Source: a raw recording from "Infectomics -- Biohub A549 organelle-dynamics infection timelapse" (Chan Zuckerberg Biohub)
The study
Live A549 human lung adenocarcinoma cells carrying fluorescent reporters are filmed in 3D over time on Mantis, a combined label-free and light-sheet microscope. With this marker, the archive holds 9 uninfected fields (well A2) and 45 fields infected with dengue virus at MOI 5 (five other wells).

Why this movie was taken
It is one of the uninfected control fields, for comparison with the infected wells; it was not chosen for any event and may be uneventful. Left: fluorescence, green = SEC61B (endoplasmic reticulum), magenta = pAL40 (viral infection reporter). From general knowledge, not the record, such sensors are anchored in the endoplasmic reticulum and move into the nucleus once the viral protease cuts them. Right: label-free phase of the same field, one plane. 67 frames, 30 min apart, 3 to 36 h after the other wells were infected (taking the archive's time as the first frame); 0.227 µm per pixel. Fluorescence is a projection that may not span the cells' whole depth, at fixed contrast with gamma 0.7; the brightest parts can saturate. Bleaching, drift and focus are uncorrected. Fields of one well can overlap.

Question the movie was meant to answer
Without virus, how do the cells, their endoplasmic reticulum marker and the reporter's brightness and location behave over this period?

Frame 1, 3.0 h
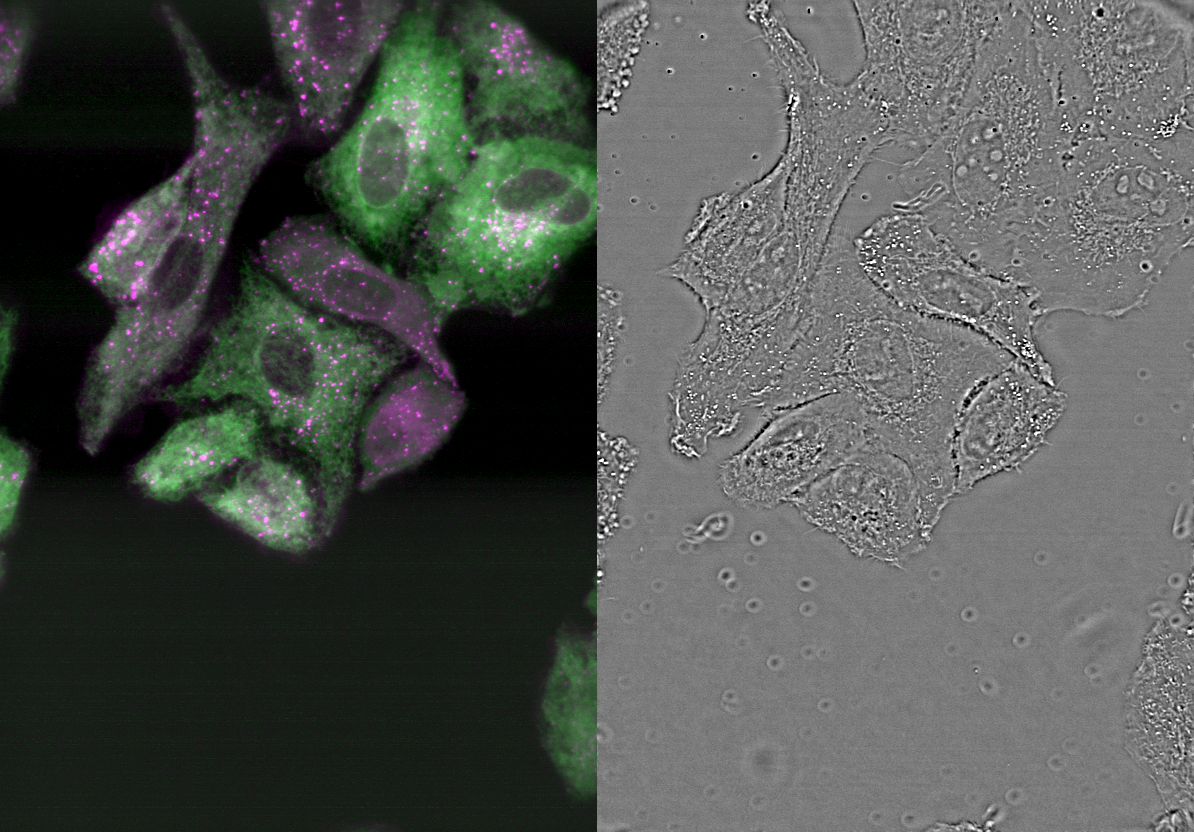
These are A549 cells, a lung adenocarcinoma line that spreads, crawls and divides on the substrate. Their endoplasmic reticulum (ER) is one continuous membrane system, running from the nuclear envelope into a peripheral network. SEC61B, a subunit of its protein-import channel, marks that membrane. Dengue replicates on ER membranes, and its protease should release an ER-anchored reporter such as pAL40 into nuclei, as shown for a similar reporter (PMC9640912). With no virus here, the field tests how much the ER and reporter vary by themselves.

At 3 h the cells form a loose, well-attached island beside open substrate, with intact nuclei and nucleoli in phase and no sign of widespread death. SEC61B outlines several nuclei, is dense around them and thins into a lacy periphery, as expected of normal ER. Its level differs greatly between neighbours, probably from unequal transgene expression.

pAL40 has two parts. Bright cytoplasmic puncta, often clustered beside the nucleus, may be endosomes or lysosomes holding reporter, or aggregates; no marker here distinguishes them. Between them, a dimmer pAL40 signal rims nuclei and follows the same fine network as SEC61B, as an uncleaved, ER-anchored reporter should. Two SEC61B-poor cells carry much of this smoother pAL40. Their nuclei are still rimmed and dimmer than the brightest cytoplasm (about 0.6 times in the compact cell), so the signal over them needs no cleavage.

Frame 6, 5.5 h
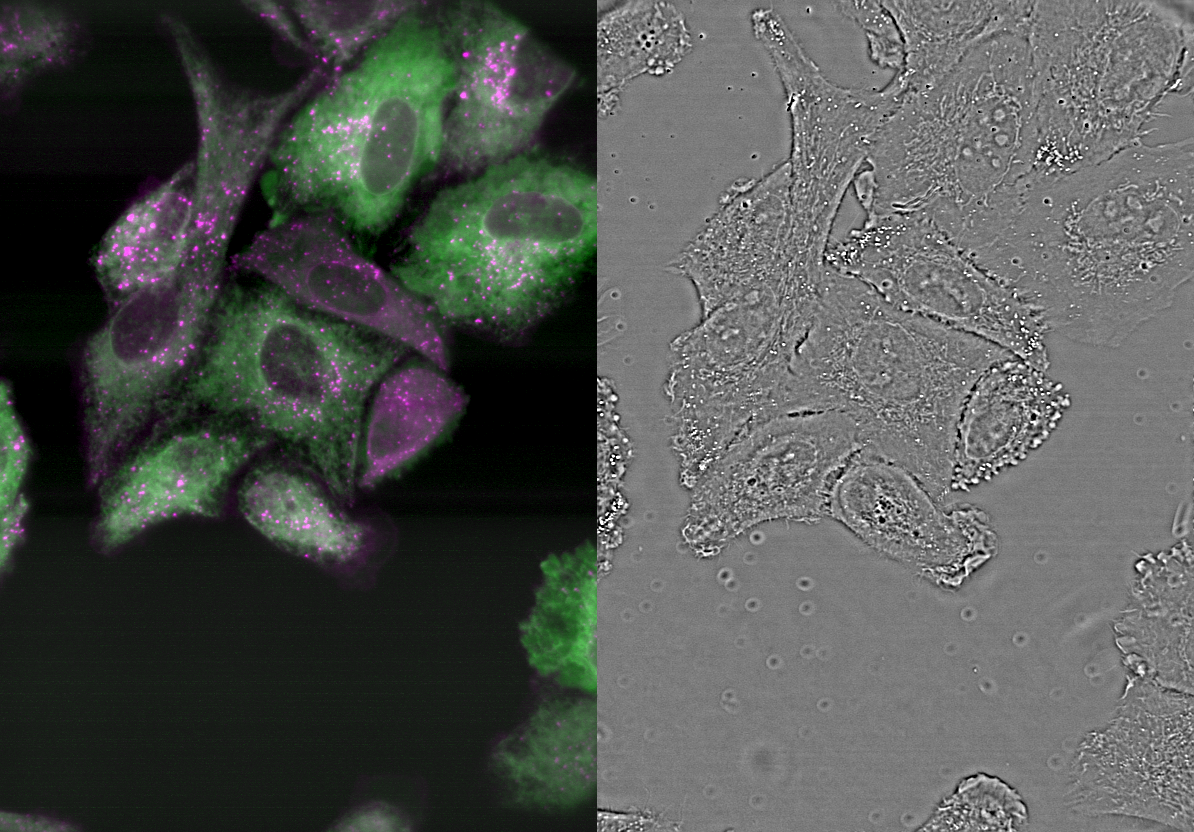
The uninfected cells are mainly migrating and rearranging their contacts, with no division or death visible. The two small cells at the island's free margin separate between 5.0 and 5.5 h. One has moved along the margin, while the other pushes a ruffled lamella onto open substrate. SEC61B barely enters that lamella, as expected if actin-driven protrusion advances ahead of the ER. Other cells move in from outside the field, including a strongly SEC61B-positive one.

The ER keeps its perinuclear density and lacy edge as cells change shape. pAL40 puncta redistribute: in one SEC61B-rich cell, scattered puncta gather beside the nucleus by 5.5 h. That would fit microtubule-based transport of endosomes or lysosomes toward the cell centre, but their identity is still unknown.

The two SEC61B-poor cells with smooth pAL40 both keep nuclei at about 0.6 times the cytoplasmic level, each edged by a pAL40 rim. That pattern fits reporter held on the ER and nuclear envelope, seen partly through cytoplasm above and below the nucleus. The compact cell's margin becomes more beaded in phase, perhaps through ruffling or blebbing. No cell shows nuclear accumulation.

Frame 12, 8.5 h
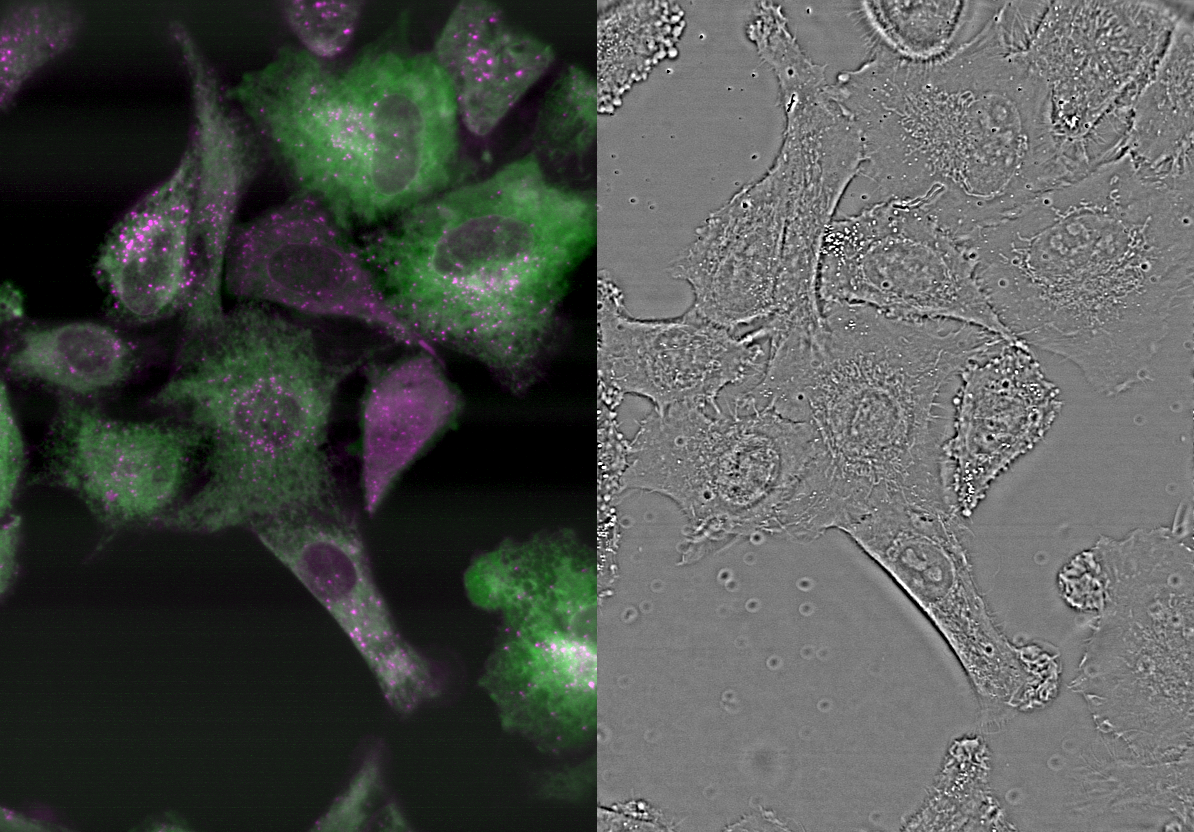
The uninfected cells are still polarizing and crawling, and one has almost certainly divided. The free-margin cell stretches onto open substrate until about 8 h, then shortens and broadens behind a ruffling front. Its nucleus sits toward the rear, with ER and pAL40 puncta ahead, an arrangement typical of crawling cells.

At the island's left edge, a long, flat cell with a clear nucleus at 7.0 h has lost its nuclear outline and begun pulling in on retraction fibres by 7.5 h, which fits mitotic entry. By 8.0 h two contracted bodies stand in its place, and by 8.5 h a small nucleated cell and a separate elongated one are spreading there. Cytokinesis followed by respreading fits well, although metaphase and the furrow fell between frames. A neighbour at the far margin also rounds up by 8.5 h, perhaps for mitosis.

In the central cell, pAL40 puncta collect around and over the nucleus without diffuse nuclear filling, so they probably overlie it. The compact cell's pAL40 rises as the cell narrows while its total stays roughly constant, so greater thickness explains the change without virus.

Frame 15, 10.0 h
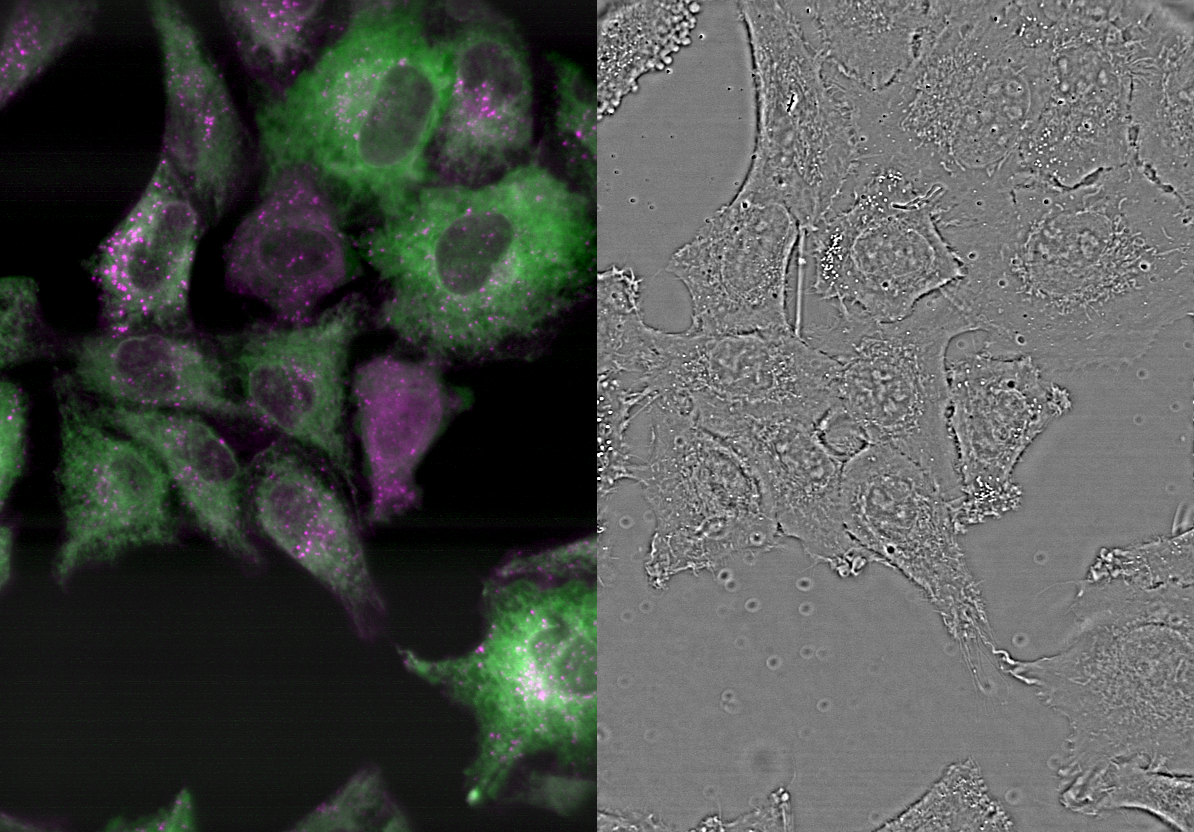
The central cell divides. Still flat at 8.5 h, by 9.0 h it has pulled in to a compact polygon, leaving retraction fibres tethered to its surroundings. SEC61B no longer outlines a nucleus but surrounds two dark zones, probably separating chromosome masses, from which mitotic ER is normally excluded. Two small cells lie there at 9.5 h; by 10.0 h both are spreading with ER-rimmed nuclei. The pAL40 puncta gathered over the nucleus at 8.5 h may therefore have been an early-mitotic arrangement. Both daughters inherit puncta, and nuclear breakdown leaves no strong nuclear pAL40, only the dim signal also seen in other uninfected nuclei.

The free-margin cell loses its ruffled front by 9.0 h, meets a process from the SEC61B-rich neighbour around 9.5 h, then shortens as its nucleus moves back toward the island. Contact may reinforce this reversal, but front collapse came first. The compact cell keeps its diffuse pAL40.

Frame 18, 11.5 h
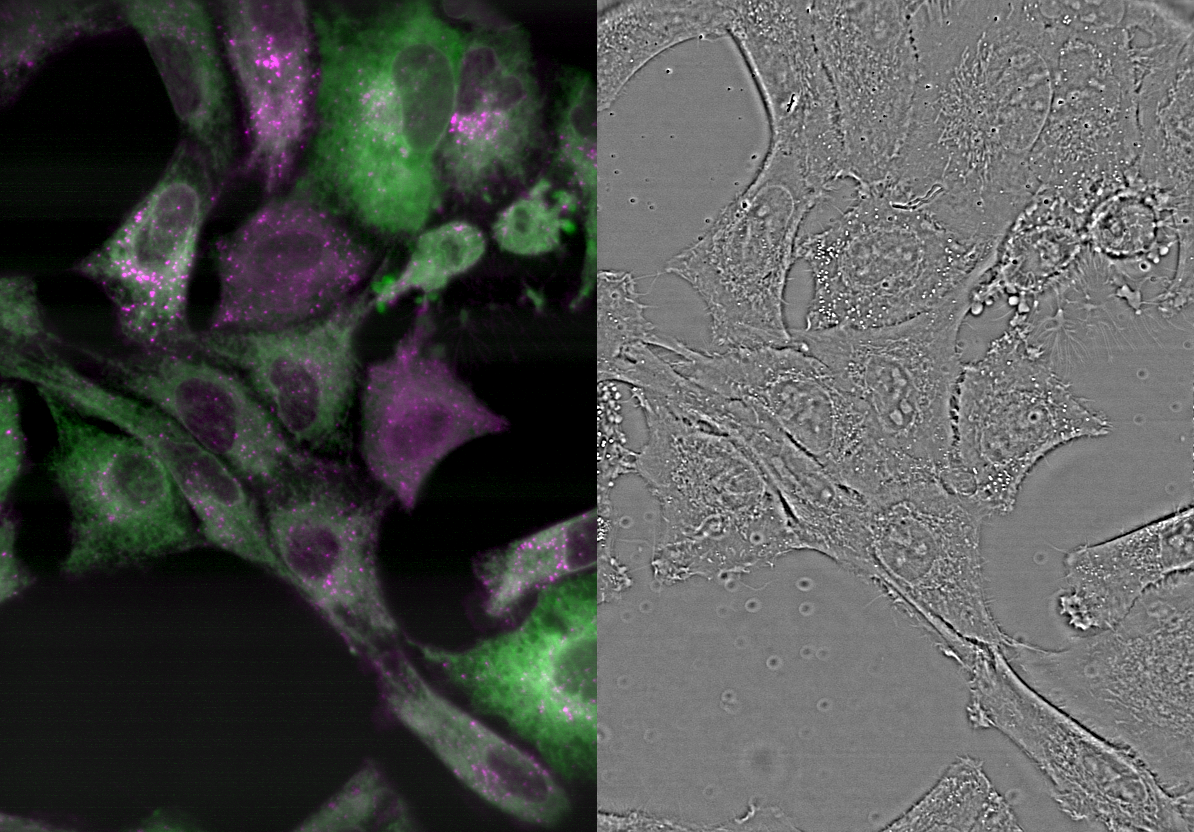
Another cell, the large SEC61B-rich one beside the compact cell, enters mitosis and apparently divides within about an hour. It is flat with a sharp nucleus at 10.0 h; by 10.5 h the nuclear outline is irregular with internal contours, probably prophase remodelling. By 11.0 h it has rounded, its ER is dense around a SEC61B-poor zone, presumably chromosomes and spindle, and pAL40 forms fewer, larger puncta. At 11.5 h two small, blebbing bodies, each with a dark centre, lie among retraction fibres. Cytokinesis fits best, since cortical blebbing often accompanies mitotic exit, but only respreading will exclude fragmentation by death. Neither body shows strong nuclear pAL40.

The compact cell spreads by about a quarter into a triangle and its pAL40 dims, while the total in the cell hardly changes, so thickness accounts for its earlier brightness. Its nucleus shows as a rimmed area still dimmer than the cytoplasm. Elsewhere an elongated cell enters behind a ruffled front and reaches the island's free margin, bridging open substrate by migration.

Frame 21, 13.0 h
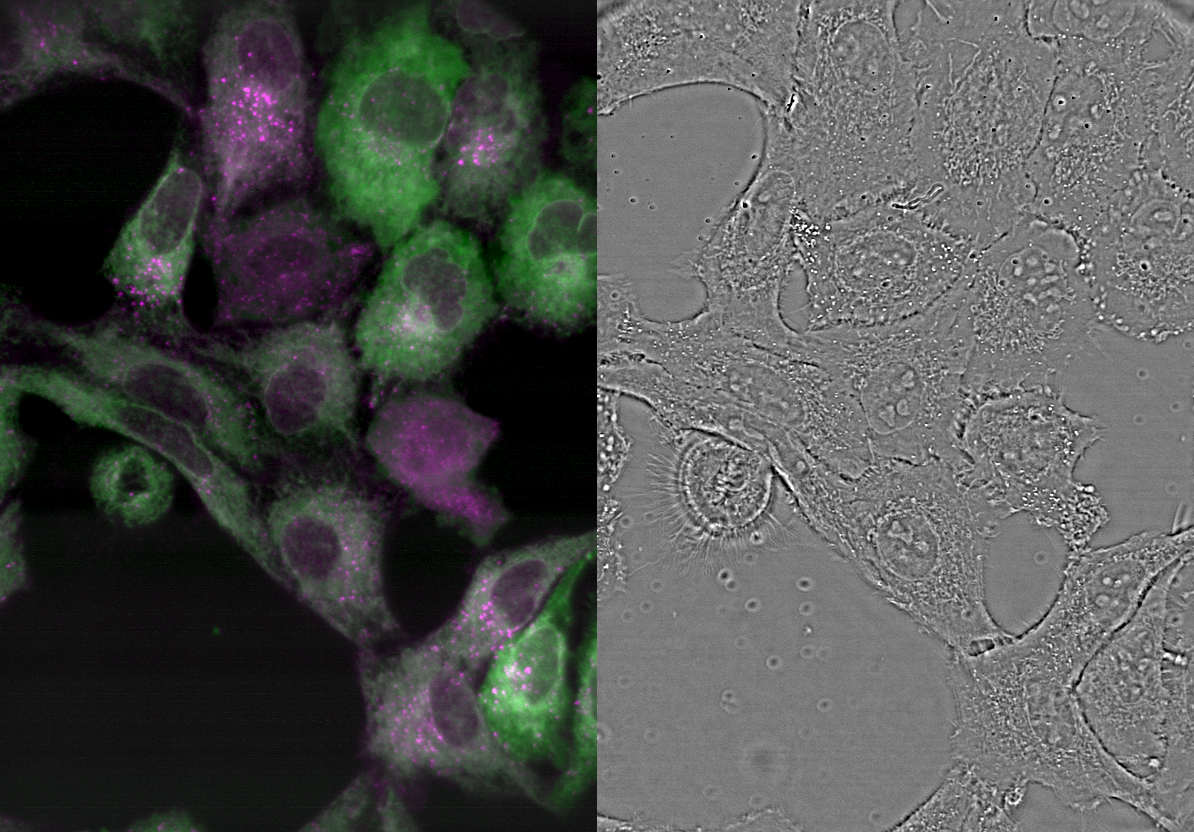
Division continues without virus, and one open question is settled: the two blebbing bodies were daughter cells. By 12.0 h they are flattening with ER-rimmed nuclei, and by 13.0 h both are well spread, which rules out fragmentation by death. Their nuclei are lobed, as can happen when the envelope re-forms around chromosomes, and pAL40 stays low in them.

The SEC61B-rich cell near the field's edge rounds up by 12.0 h, and by 12.5 h two bodies lie in its place, one with an ER-rimmed nucleus, so it probably divided too. Its pAL40 again gathers into a few large puncta, which remain beside the re-formed nucleus. Across the island, another cell goes from flat at 12.5 h to round at 13.0 h, with retraction fibres and ER encircling a SEC61B-poor centre, probably mitosis.

The compact cell contracts and pushes out a new lobe as its diffuse pAL40 brightens, again consistent with thickness. An incoming migrating cell meets the bridging cell, which broadens.

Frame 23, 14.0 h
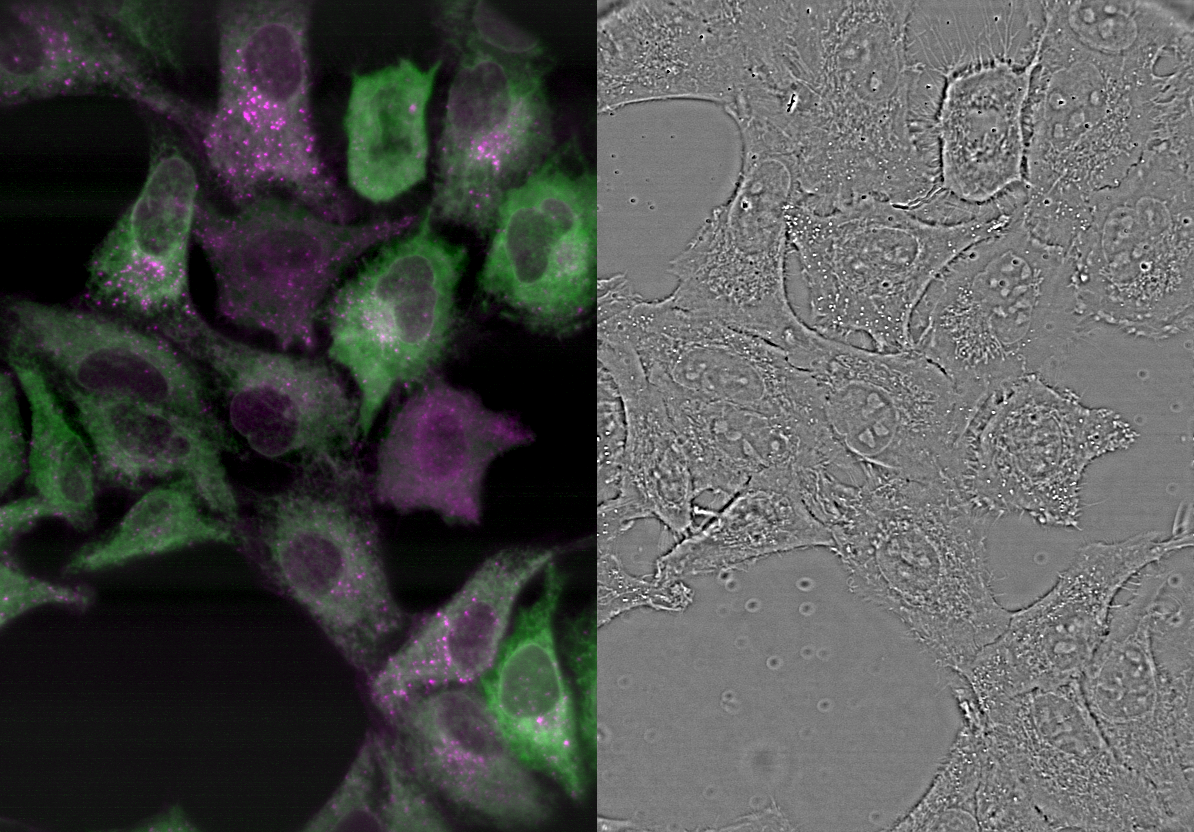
Mitosis continues without virus, with one cell finishing as another enters. The rounded cell at the island's margin has divided: by 13.5 h two daughters with ER-enclosed nuclei are already spreading in its place, confirming the suspected mitosis, and by 14.0 h they are elongating. Their pAL40 stays mainly in sparse puncta, with no strong nuclear signal. The slender neighbour beside them widens as its nucleus becomes less elongated.

The large SEC61B-rich cell at the top loses its sharp nuclear outline by 13.5 h while still broad, then contracts by 14.0 h into a compact body tethered by retraction fibres. Dense ER now surrounds a SEC61B-poor centre, probably the chromosomes and spindle. This order fits nuclear envelope breakdown preceding most of the shape change.

Of the earlier daughters with lobed nuclei, one now has a smoother nucleus while the other remains lobed. The compact cell draws in its lobe and flattens; its diffuse pAL40 dims again, as thinning would predict, without clear new nuclear accumulation.

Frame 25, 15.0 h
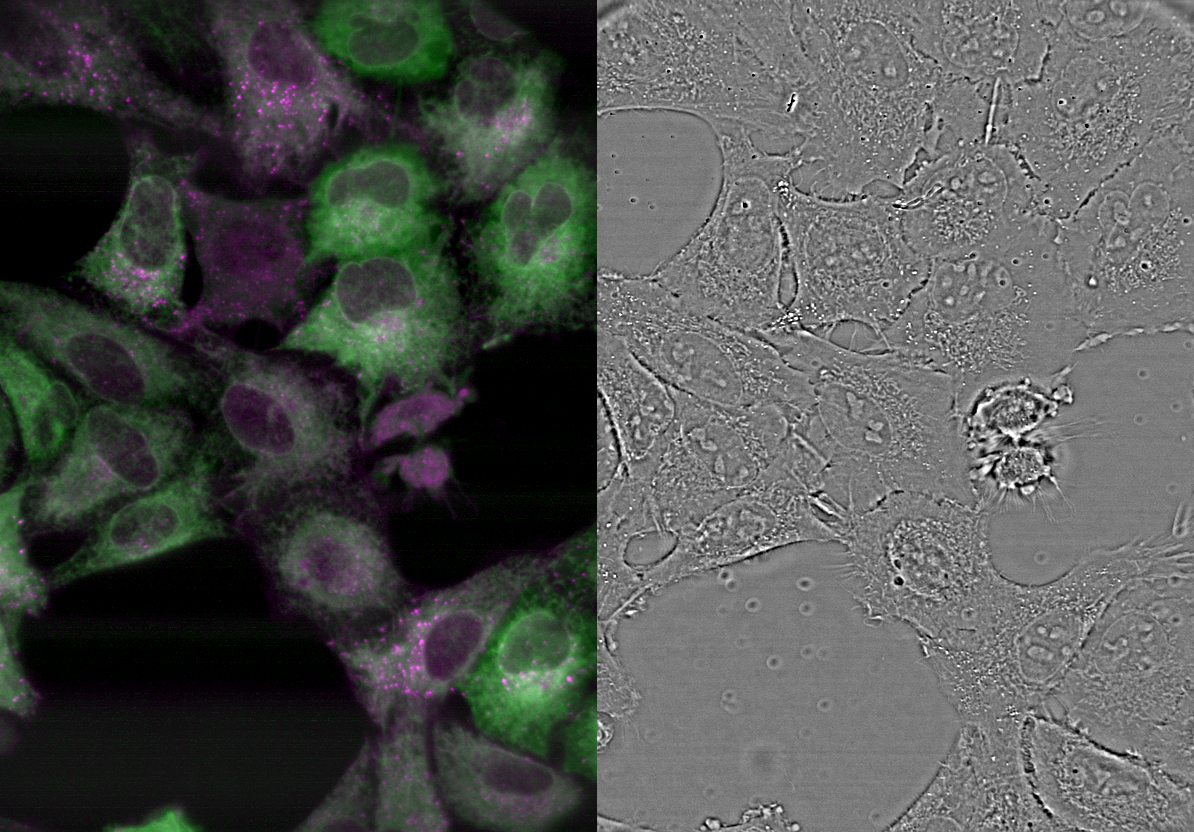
Two more divisions probably occur without virus. The large SEC61B-rich cell goes from rounded at 14.0 h to two daughters with ER-enclosed nuclei at 14.5 h, confirming mitosis. Both are flattening by 15.0 h, and a straight, bright strand between them in phase is perhaps the remaining intercellular bridge. The lower daughter's nucleus is lobed, like the earlier pair's, and its pAL40 clusters beside the nucleus.

The compact cell with diffuse pAL40 rounds by 14.5 h and becomes two blebbing bodies with retraction fibres by 15.0 h. Cytokinesis is most likely, given the earlier pair that respread, but death is not yet excluded. Both bodies carry diffuse pAL40, so whatever sets that distribution did not keep this cell from rounding and splitting.

In the cell below the compact one, ER and pAL40 puncta draw in around and partly over the nucleus by 15.0 h, blurring its edge. The cell stays spread and a SEC61B-poor nuclear core remains, so cytoplasm moving over the nucleus explains the signal there better than a broken nuclear barrier or protease cleavage.

